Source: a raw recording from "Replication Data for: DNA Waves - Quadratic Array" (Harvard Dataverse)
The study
Cell-free polymer physics, with no cells or enzymes. Solutions of purified, fluorescently stained DNA are driven by pressure through a square array of fixed micropillars and filmed. DNA length, concentration, buffer and pressure vary between recordings.

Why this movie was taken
It is one of the collection's recordings at different pressures, not chosen for what it shows, and may be uneventful. Phage lambda DNA (48.5 kbp), 100 ng/uL in 5x TE with beta-mercaptoethanol (inferred 3%), nominal pressure 66 mbar; when pressure was switched on or off is unknown. Single-panel widefield fluorescence, 10x, mid-array (inferred). Grey is DNA-bound dye (YOYO-1 per the paper); brightness roughly follows local DNA amount and illumination. Pillars (about 18 um pitch) and walls are dark. Single molecules are not resolved. Flow direction along the channel is not recorded, and fluid can pass several pillars between frames. About 1.60 um/pixel (inferred); 225 frames, 42.1 ms apart, 25.26 to 34.69 s of a 60 s recording, exposure 19 ms. Pairs of raw frames are averaged; contrast is fixed within the movie (gamma 0.8) and not comparable with other movies.

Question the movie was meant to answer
At this pressure, how is DNA fluorescence distributed across the array, and does the distribution change over time, and if so where and how?

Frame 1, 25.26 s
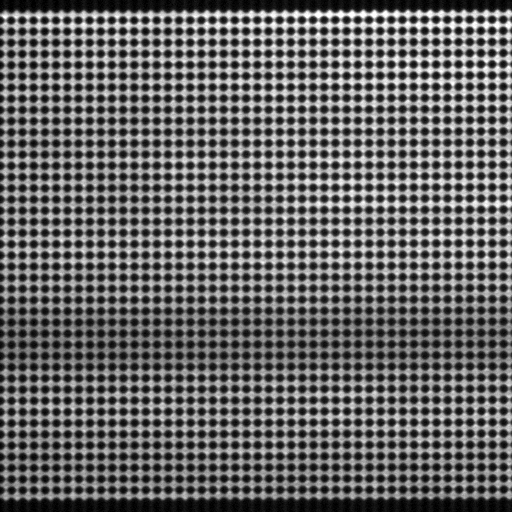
The system is a solution of lambda DNA moving through a microfluidic post array, with no cells or enzymes. Each 48.5 kbp molecule is a coil about a micrometre across at rest, with a contour length of roughly 16 µm or more once dyed, close to the pillar pitch. In other work with lambda DNA in the same 5x TE, 400 µg/mL was about four times the overlap concentration (PMC10893274), so at 100 ng/µL neighbouring coils probably just touch. The salt in 5x TE screens the DNA's charge. Flow between pillars should repeatedly squeeze and stretch the coils, which recoil entropically and make the fluid elastic. In denser lambda DNA at high flow velocity, such elasticity produced device-scale travelling waves of concentration in square arrays (PMC10893274). The recording tests whether DNA stays evenly spread at 66 mbar.

Now DNA fills every gap between the pillars from wall to wall, but its signal is uneven. A dimmer lane about six pillar rows wide runs parallel to the walls, off the midline, along the whole visible length, with roughly a quarter less signal than its neighbours. DNA signal is stronger on the lane's wider side, especially along one wall and in faint streaks between rows. The slow brightening toward one end of the view recurs in recordings of this field at other pressures, so it is probably illumination; the lane does not recur on these rows, so it is probably a stream poorer in DNA. One frame cannot show whether the fluid is moving.

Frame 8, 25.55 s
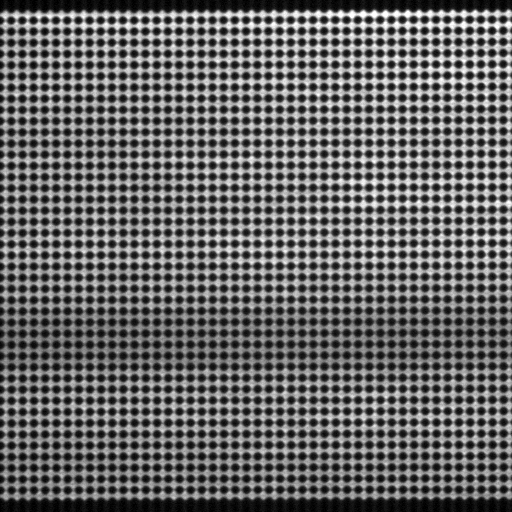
The DNA solution is flowing, and it carries its local unevenness along the channel over these 0.29 s. On the dim lane's wider side, a pair of DNA-rich streaks on neighbouring rows extends toward the stronger-signal end of the view. The rear edges of both shift by nearly three pillars toward that end, about ten pillars per second, while the streaks stay on their rows. Fixed illumination cannot do this, so DNA-rich and DNA-poor fluid is being carried through the gaps. At this pace the pattern moves less than half a pillar between frames, slowly enough to be followed. The coils are probably stretched as they pass each pillar, but single molecules are not resolved.

The broad distribution holds: the dim lane stays on the same pillar rows along the whole visible length, and the DNA beside the wall on its wider side remains strong. Such persistence fits a DNA-poor stream aligned with the flow, carried along its own length. No wave crosses the array.

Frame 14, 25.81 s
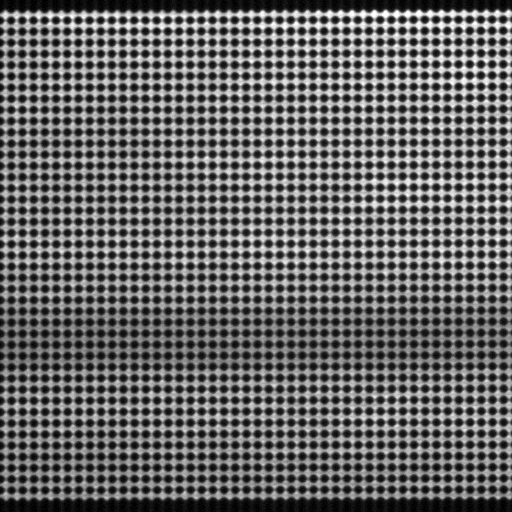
The DNA solution keeps its broad distribution while the richer streaks within it drift on along the channel. On the dim lane's wider side, the streaks' rear edge, with slightly DNA-poorer fluid behind it, shifts by roughly two to three pillars over 0.26 s, toward the end of the view where DNA signal is stronger. The shift is gradual and continues at the same pace as before, which fits a concentration pattern carried by the flow and not random flicker.

The streaks stay within a few rows and parallel to the walls. Little spreading across rows is expected, because micrometre-sized coils diffuse slowly and the flow runs straight between rows; elastic stresses may also help sustain the unevenness, but that is a guess. The dim lane keeps its rows, as a DNA-poor stream fed from upstream would. No wave crosses the array.

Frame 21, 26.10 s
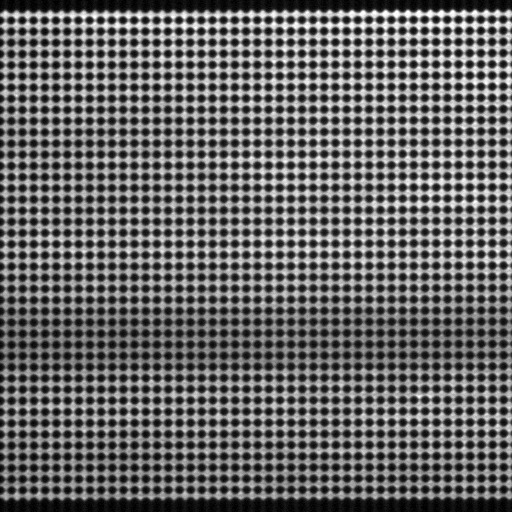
The richer DNA streak on the dim lane's wider side keeps drifting along the channel, and it weakens slightly. Its rear edge recedes by two to three more pillars toward the stronger-signal end over 0.29 s, about the same pace as before, and moderately DNA-rich fluid fills the gaps behind it. That continuity supports carriage by the flow. The weakening could mean that the streak's densest part has left the view or that its DNA is being mixed and stretched out; both may contribute.

A small bright parcel a few rows beyond the dim lane, on its narrower side, moves about two pillars the same way and can be followed through the frames between, so it is one DNA-rich parcel. The drift is therefore not confined to one side: the fluid on both sides of the lane moves together along the channel, as pressure-driven flow should.

The dim lane stays put, so the broad cross-channel distribution remains steady at this timescale, and no wave crosses the array.

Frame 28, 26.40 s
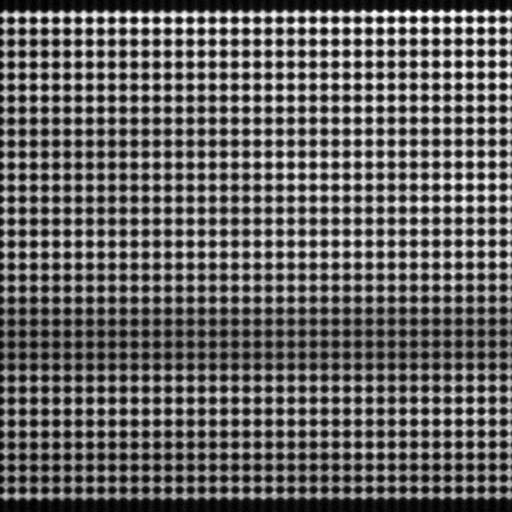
The DNA solution keeps its steady cross-channel pattern while the same DNA-rich streak continues through it. On the dim lane's wider side, the streak's rear edge recedes by another two to three pillars toward the stronger-signal end, so the soft richer patch remaining there is the tail of the earlier streak, not a new arrival. Its contrast is low, but its motion is unbroken since the start. The fine mottling between pillars moves the same way at about ten pillars per second, or roughly 180 µm/s, on both sides of the lane. Since mottling and streak travel together, the pattern probably moves with the fluid and marks its direction.

On the narrower side, the compact bright parcel fades into its surroundings. At this pace it should still be in view, so its DNA has probably been drawn out and mixed between the pillars.

The dim lane neither fills nor widens. If it is a DNA-poor stream, exchange with its neighbours is slow compared with its passage through the view. No wave crosses the array.

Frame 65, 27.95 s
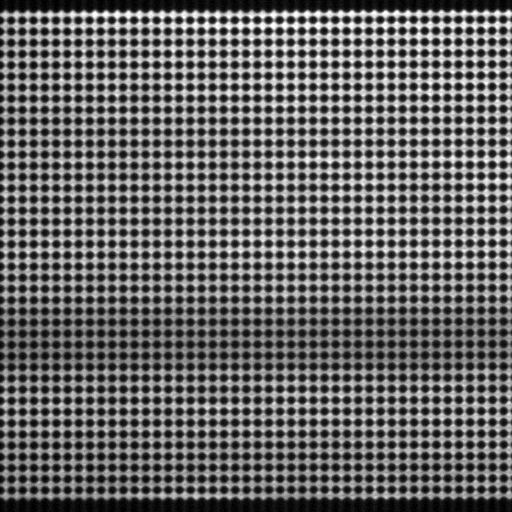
The flow carries the early DNA-rich streak out of the view during these 1.55 s, and slightly poorer fluid takes its place. On the dim lane's wider side, the streak's rear edge sharpens as it nears the stronger-signal end and passes out at about 27.2 s, after which DNA signal on its rows there drops by several percent. Weaker streaks follow on nearby rows at the same pace, about ten pillars per second, with no regular period. Beside the wall on the wider side, longer DNA-rich and DNA-poor stretches also slide past, somewhat more slowly than the interior pattern, as drag at the wall would predict. Probably each streak is a modest excess of DNA already present in the incoming fluid and drawn out along the flow; no single molecule is visible.

The dim lane keeps its rows, width and depth, although the fluid in it has moved about a third of the view. The DNA-poor stream must therefore extend far along the channel or be supplied continuously from upstream. No wave crosses the array.

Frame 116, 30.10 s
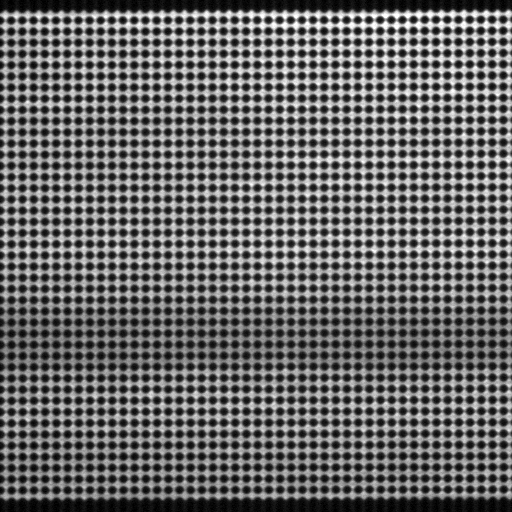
Slightly DNA-richer fluid begins to enter the view from upstream during these 2.15 s. On the dim lane's wider side, DNA signal near the upstream, weaker-signal end rises by about 2%, and by about 5% along a few rows, while the middle and downstream parts rise by only about half as much. The rise begins upstream and spreads with the flow, which fits incoming DNA better than a change in the lamp, since a lamp would brighten the whole view at once. Faint streaks on individual rows keep drifting downstream at about ten pillars per second, unchanged. The extra DNA is spread over many rows with a ragged leading edge, so it looks like a change in the incoming solution and not an elastic wave.

The dim lane keeps its rows and does not fill. Since the first frame the fluid has moved about one full view length, so the DNA-poor lane must be continually resupplied from upstream. Its narrower-side neighbours brighten by about 1%.

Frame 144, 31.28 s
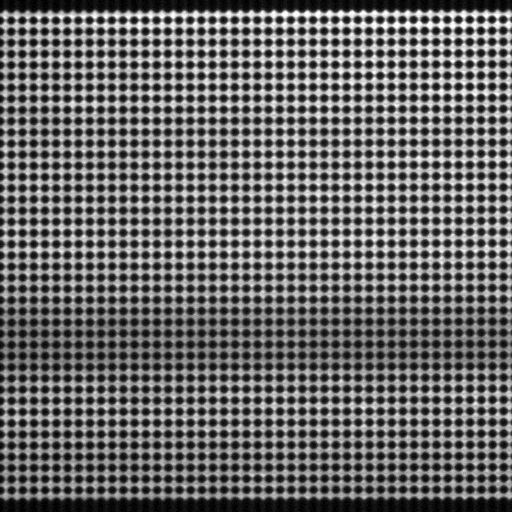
The DNA-richer fluid advances into the middle of the view during these 1.18 s. On the dim lane's wider side, DNA signal rises by about 1% in the upstream and middle parts, and by about 2% in mid-view along the rows where it is strongest, but by less than half a percent at the downstream end. Brief bright spots and short streaks on individual rows are carried downstream at the same ten pillars per second, so they are features in moving fluid and not flicker.

The excess is small compared with the DNA already in every gap, so it is hard to see by eye, yet DNA is slowly accumulating in this view because the incoming solution is richer than the solution leaving. The dim lane keeps its rows and width while its neighbours gain DNA, so little of the extra DNA crosses into it. The fluid moves about a quarter of the view in this time, and sideways diffusion of micrometre-sized coils is far too slow to cross several rows. No regular wave crosses the array.

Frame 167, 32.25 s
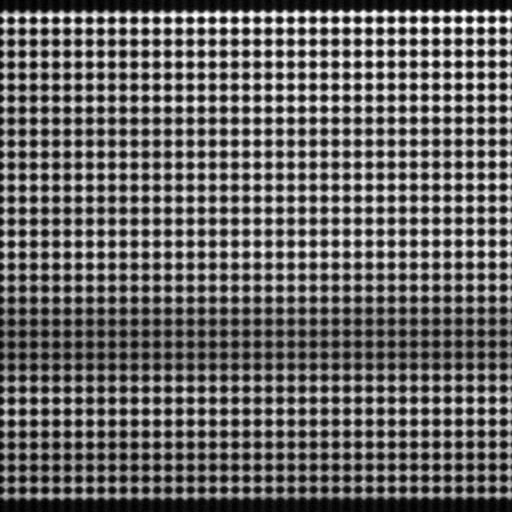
The DNA-richer fluid moves past the middle of the view over these 0.97 s. On the dim lane's wider side, mid-view DNA signal rises by a further 1% or so, and by about 3% along the richest rows, while the downstream end has hardly changed. At the upstream end the excess has stopped growing, and on one of the rich rows it has started to fall, so a broad, diffuse pulse of richer solution seems to be passing. The dim lane stays on its rows.

The same laboratory uses 1.43 s as the relaxation time of its lambda DNA (PMC10893274), measured for work with more concentrated solutions than this one. If that value is near right here, a coil passes about ten or more pillars before it can fully recoil, so elastic effects are expected. Yet this second is shorter than one such relaxation time, so it cannot by itself show that no instability would grow. What it does show is drifting unevenness at constant speed, without the regular bands expected of elastic waves.

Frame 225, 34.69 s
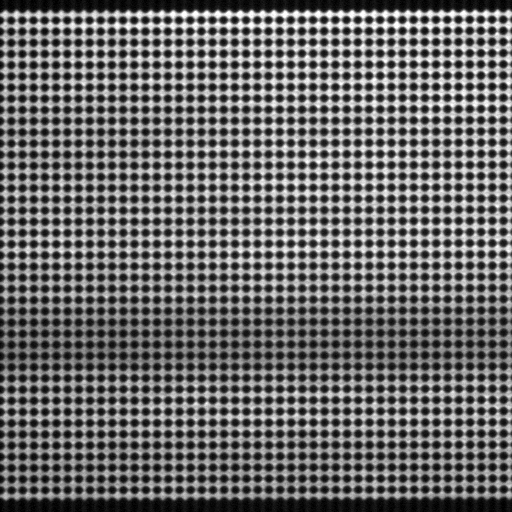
The DNA-richer fluid reaches the downstream end of the view during these 2.44 s. On the dim lane's wider side, DNA signal there rises by about 2%, and by about 6% along the richest rows, while the same rows upstream have begun to fall back, so the excess is a broad pulse carried through. A strong DNA-rich stretch also enters along the wall on the wider side at about 33 s and slides downstream for almost half the view. The streaks and mottling still move at about ten pillars per second.

Over the full 9.4 s, then, DNA is arranged in lanes that hold their rows, while the amount carried along those lanes changes by several percent as the incoming solution varies. The lane's neighbours gain slightly more DNA than the lane, so it stands out a little more than at the start. Its constancy, while fluid crosses the view about twice, fits a DNA-poor stream sustained from upstream with little sideways mixing. Crowded coils probably stretch and recoil around the pillars at this pressure without their elastic stresses organising into visible waves.

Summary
Lambda DNA coils, probably near their overlap concentration at 100 ng/µL, fill the gaps of the pillar array. Flow should stretch them between pillars and entropic recoil should make the solution elastic; neither is visible here. The DNA solution flows steadily toward the stronger-signal end: streaks and fine mottling on both sides move together at about 8 to 11 pillars per second, roughly 150 to 200 µm/s. At 26 mbar the mottling moves the same way at only about two pillars per second. A dimmer lane about six rows wide keeps its rows throughout, with about a quarter less signal than its neighbours. An early DNA-rich streak on the lane's wider side drifted out of view at about 27.2 s. From about 29 s, slightly richer fluid entered upstream and reached the downstream end at about 33 s. It raised DNA signal on the wider side by about 5% overall, and by more along a few rows; a rich stretch also entered beside the wall at about 33 s.

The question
Mostly answered. DNA fluorescence is uneven across the array: a dim lane lies between brighter regions and the signal peaks beside one wall. The lane is probably a real DNA-poor stream, because in recordings of the same field at 26, 522 and 2000 mbar it is absent or lies on other rows; the brightening along the channel recurs in all of them and is probably illumination. The distribution does change: lanes hold their rows, but the amount of DNA carried along them varies by several percent and these variations travel with the flow. The late rise began upstream and is absent at 26 mbar, so it is not readily explained by the lamp. I saw no regular train of waves, whereas large slanting bands cross the array at 2000 mbar. Absolute DNA concentration was not measured.

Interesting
1. The dim lane is resupplied while fluid crosses the view about twice. It could come from uneven filling upstream or from solution left over from an earlier pressure; at 26 mbar the whole narrower side is dim, which fits slow replacement of old solution. Filming the inlet, or the same pressure for several minutes, would separate these.

2. The richer pulse arrives on many rows with a ragged edge, strongest on a few. It probably reflects variation in the incoming DNA drawn out along the flow, although a weak elastic contribution cannot be excluded. Tracer beads would compare pattern speed with fluid speed; repeating it with short DNA at matched viscosity would test elasticity.

3. The absence of waves fits the modest flow speed. With the 1.43 s relaxation time used by the same laboratory (PMC10893274), this flow gives a nominal Deborah number of roughly 15, whereas waves around triangular pillars in denser lambda DNA began above about 100 (PMC10603618). Geometry and concentration differ, so this is only a guide; stepping the pressure upward in this device would find the threshold.

